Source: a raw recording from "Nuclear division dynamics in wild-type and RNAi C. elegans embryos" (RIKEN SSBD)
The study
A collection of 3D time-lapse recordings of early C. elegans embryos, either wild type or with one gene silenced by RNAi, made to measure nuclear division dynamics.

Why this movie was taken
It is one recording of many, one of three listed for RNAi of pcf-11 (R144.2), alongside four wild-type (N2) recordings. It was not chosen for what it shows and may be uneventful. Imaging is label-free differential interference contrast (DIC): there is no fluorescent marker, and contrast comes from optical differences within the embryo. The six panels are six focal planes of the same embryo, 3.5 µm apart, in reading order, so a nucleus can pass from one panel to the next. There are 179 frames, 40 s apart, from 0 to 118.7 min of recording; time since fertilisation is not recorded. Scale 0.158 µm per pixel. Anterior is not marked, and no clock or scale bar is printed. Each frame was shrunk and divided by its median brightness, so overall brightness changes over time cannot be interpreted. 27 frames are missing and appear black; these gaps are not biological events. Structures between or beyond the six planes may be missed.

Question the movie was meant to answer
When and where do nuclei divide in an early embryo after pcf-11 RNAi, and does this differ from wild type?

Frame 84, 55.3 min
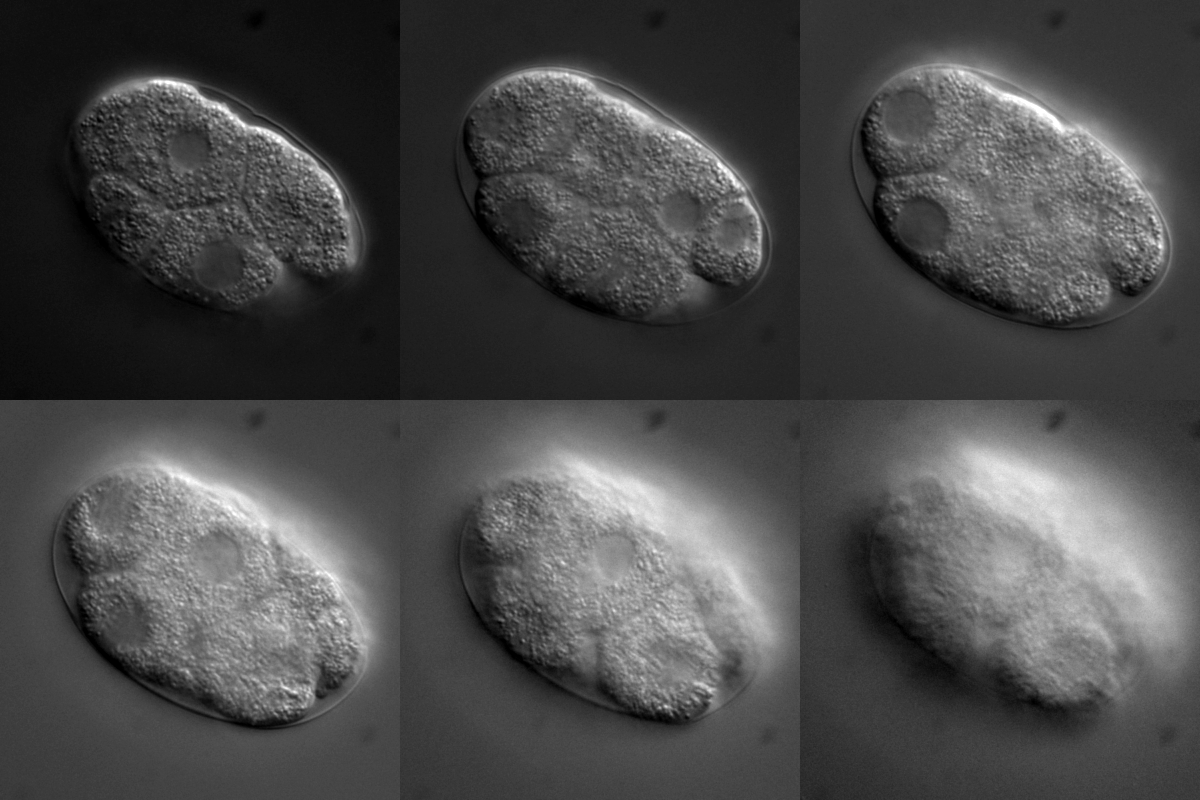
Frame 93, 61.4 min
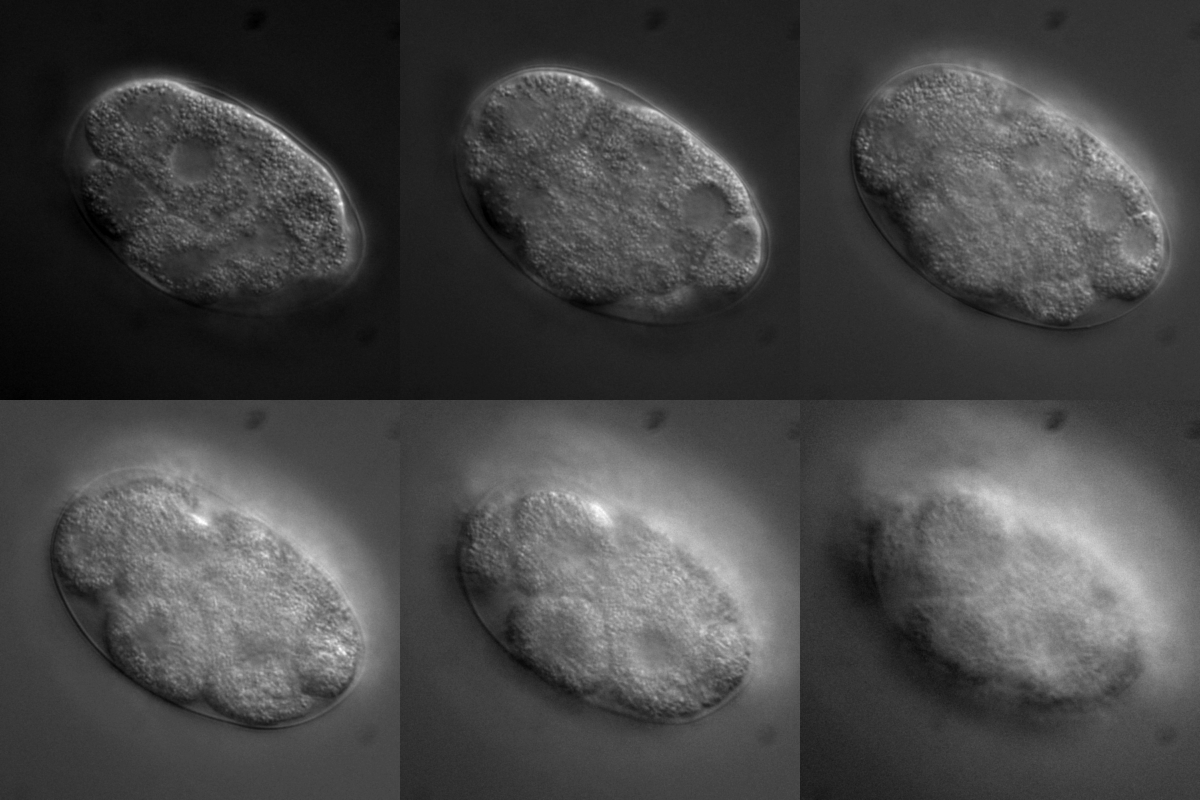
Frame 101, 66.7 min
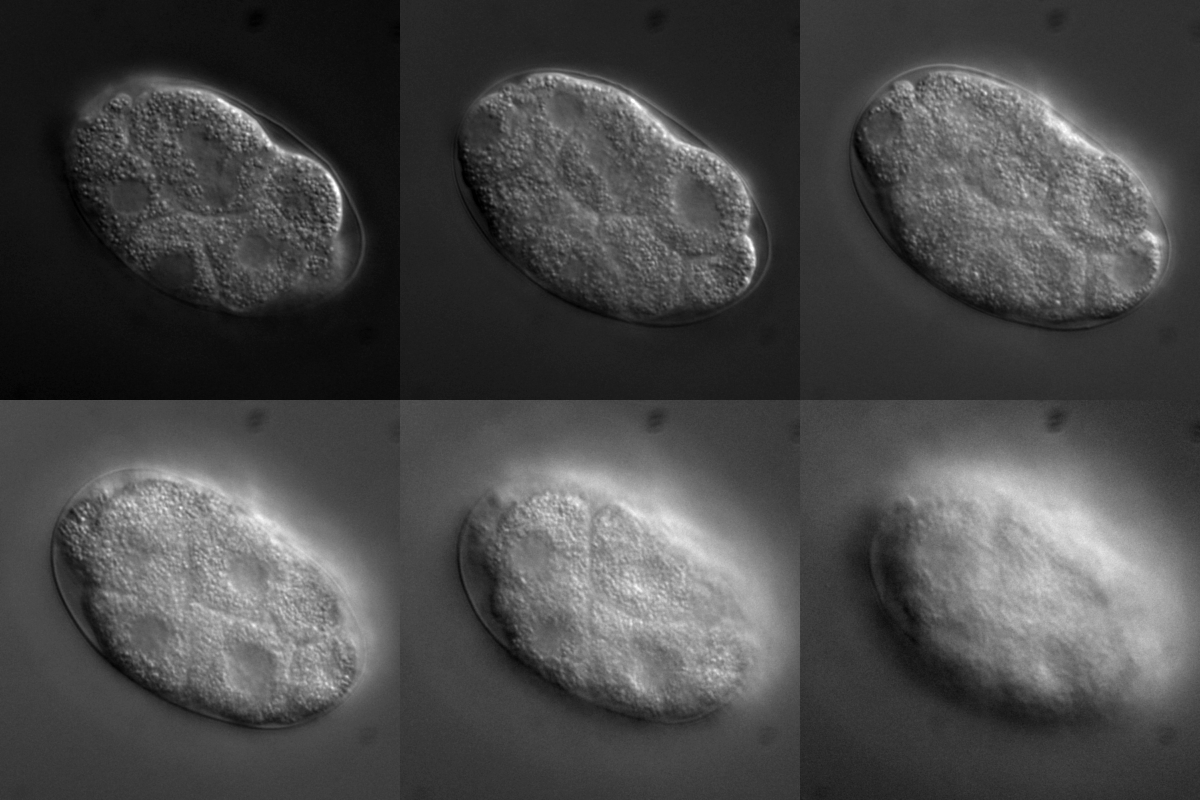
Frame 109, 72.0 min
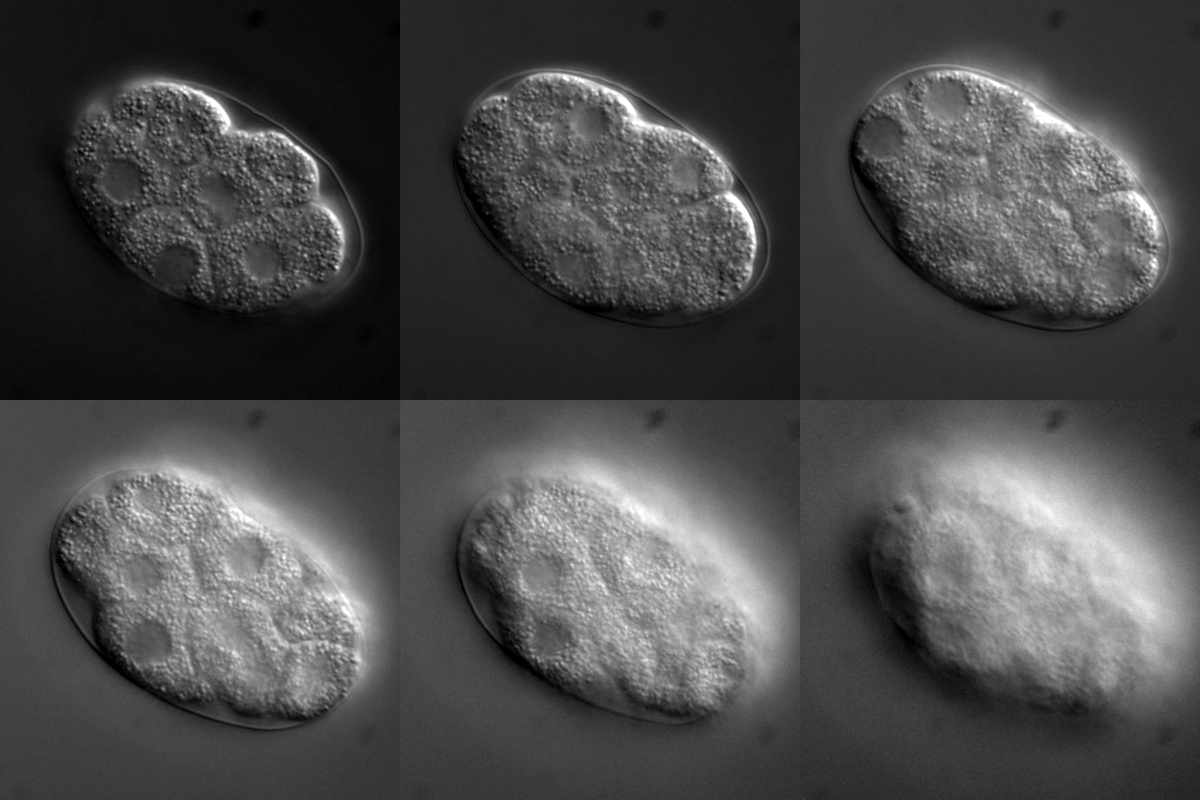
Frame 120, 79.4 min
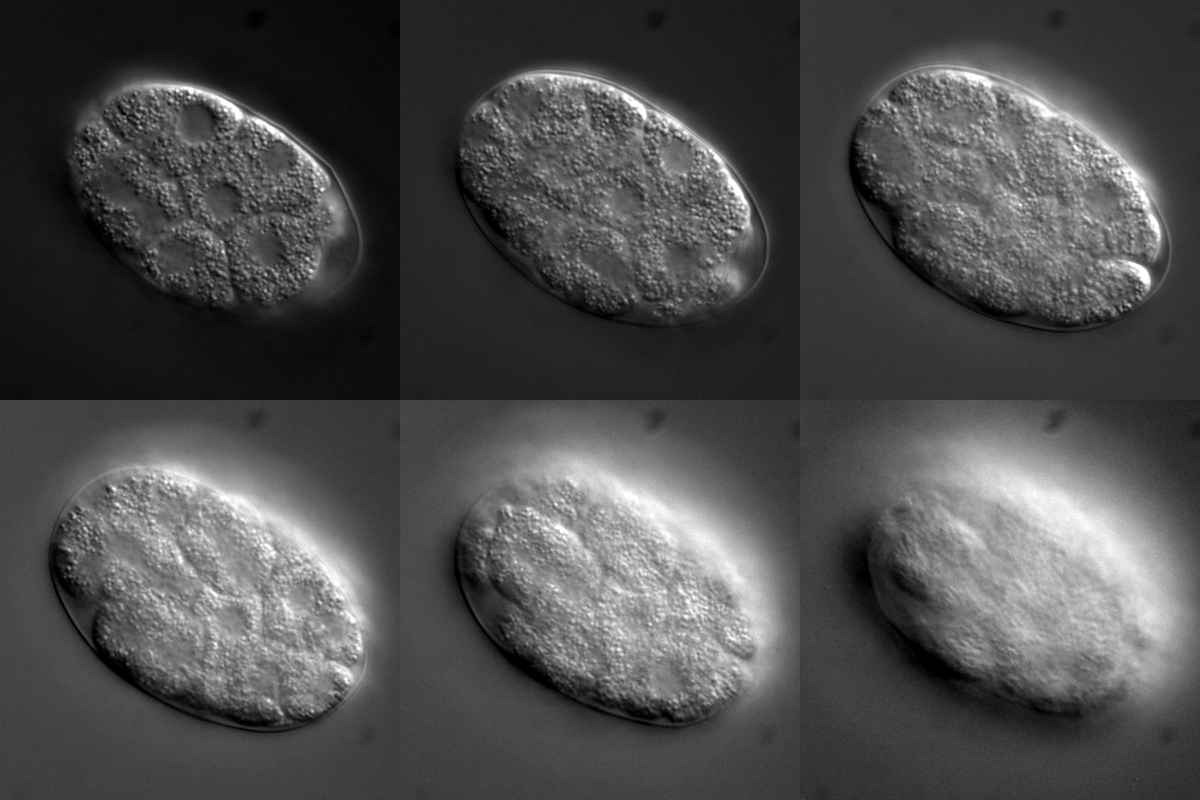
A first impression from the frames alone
The flank cleft closes during each later AB mitotic round and reopens in AB interphase. Seen: the flank is smooth or nearly so at 61.4-64 min, 76.7-81.4 min and 108-111.4 min, all within AB rounds. It is indented at 66-74 min, about 83-104 min and 112.7-118.7 min, when AB nuclei are distinct. Two closures coincide closely with AB nuclear loss (76.7 min and 105.4-106.7 min), and reopening follows nuclear re-formation. The pattern is imperfect: the cleft had already flattened at 53.3-54 min, with AB cells in interphase. Established: cells round up and stiffen in mitosis, and the eggshell confines the embryo. Inference: AB rounding may press neighbours together and close the cleft mechanically, and relaxation would let it reopen. If so, the 105-110 min closure over Ep need not mark completed ingression, and reopening by 112.7 min is expected. MS-lineage divisions (about 48, 68 and 91 min) could instead drive the openings, which would be an equally testable clock.

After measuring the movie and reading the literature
Embryo's flank dents and smooths with its divisions
In one early worm embryo a flank is dented and then smooth again three times; it is smoothest while the AB cells divide, but two of its three closures come before the AB cells lose their nuclei, and two of its four dents begin as division furrows of the flank's own cells.

What is missing comes first. No division was delayed, no membrane was labelled, lineages were named from position and timing, and the gap was measured in one embryo. Cause is therefore untested.

The alternation is real in that embryo. Traced in every intact frame, the flank gap is small near 61, 74-83 and 107-113 min, and larger near 68-73, 89-101 and after 116 min. Background drift is a fraction of a pixel. The panels are single focal planes, not projections, and brightness normalisation cannot move an edge by several micrometres. Missing frames blur the timing of closures 2 and 3 by about 1 min, and rolling within the shell is not excluded for them.

The gap is smaller in all three AB mitotic windows, 0.64 against 1.27 um. The shift-test fraction is 0.034 in plane 1, up to 0.06 in plane 2, and not significant in plane 3. Windows were scored unblinded. An automated nuclear index showed little correlation, though it was a poor clock.

The claim that the cleft closes during each AB round fails: 1 of 3 closures coincides, and 2 of 3 precede AB nuclear loss. Nor is it one cleft; pits appear at different places along the flank.

Two of four openings begin as furrows that divide one large flank cell, presumed EMS at 48 min and MS at 67-69 min. In two N2 embryos, 4 of 4 such furrows, judged by eye, closed before AB nuclear loss. Measuring them failed because the tracer missed visible pits. In one of those embryos another flank pit is open during AB4 mitosis, which speaks against a general rule in either form. Neither pcf-11 replicate was scored.

The third gap begins at 83-85 min, before the presumed MS daughters lose their nuclei, so flank-cell cytokinesis does not explain its start. Its closure looks like cells covering the endoderm, in the published order (PMC3583717). The last opening is unexplained.

AB rounding remains possible as a contributor. It starts up to 7 min before the end of metaphase (PMC10070942), and each half-opening follows AB mitosis by about 4-6 min. Because the lineages divide in a fixed sequence, correlation cannot separate the clocks; delaying AB division alone would. What is new is small: a DIC time course of this gap in one embryo.

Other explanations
AB mitotic rounding is the main driver of closure (about 20%). For: gap low in 3 of 3 AB windows; half-opening follows the end of AB mitosis by about 4-6 min in 3 of 3 cycles; closure 3 coincides with AB16 mitosis. Rounding begins up to 7 min before the end of metaphase (PMC10070942), so prophase rounding could overlap closures 1 and 2. Against: 2 of 3 closures precede AB nuclear loss; an N2 flank pit is open during AB4 mitosis; the automated nuclear index shows little correlation. Untested by perturbation.

MS-lineage divisions alone drive all openings (about 10%). For: 2 of 4 openings, counting EMS. Against: opening 3 begins too early, and the last is unassigned.

Rolling or redistribution of space in the shell (about 10%). Stage drift is excluded (background shift median 0.1 px, 95th percentile at most 0.5 px). Tissue below the flank shifts no more across closure 1 (f81-82, at most about 5 px) than in control pairs (up to about 10 px). Registration was poor, and pairs f110-112 and f159-161 span a missing frame and gave unreliable shifts, so rolling is not excluded for closures 2 and 3. A posterior gap is visible while the flank is smooth but was not measured.

pcf-11 RNAi effect: untested for the long third gap; the first two furrows are seen in N2 by eye.

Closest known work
PMC3583717 (opened, passages), nearest. Same: ventral covering of Ea/Ep; mesodermal cells extend first, AB neighbours divide about 10 min later, and the remaining neighbours extend about 7 min after that. Differs: fluorescent membrane and myosin; no gap series over successive AB rounds in the passages read. Left as new: only the DIC time course of the flank gap in one embryo, and its unproved phase relation to AB mitosis.

PMC10070942 (opened, passages). Same: mitotic rounding in 76 cell types. Differs: per-cell sphericity and volume, not a cleft coupled to another lineage.

PMC9148568 (opened, passages). Same: empty space in the eggshell constrains arrangement. Differs: nothing periodic in the passages read.

PMC13072950 (opened, passages) and PMC10016700 (abstract only): late ventral cleft closure, a different structure.

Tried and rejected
- Whole-embryo texture segmentation included the eggshell line; not used for depth.
- Automated nuclear index: poor clock, result unfavourable to AB coupling but not decisive.
- Dark-edge tracing in two N2 movies missed visible pits, so its flat output is no evidence of absence.
- Tissue registration for rolling: poor correlation, unusable where a frame is missing.
- Plane 3 edges were noisy; not used for timing.
- Dorsal and posterior gaps not measured. Replicate flanks not scored.
- Search for pcf-11 embryonic phenotypes gave nothing relevant.

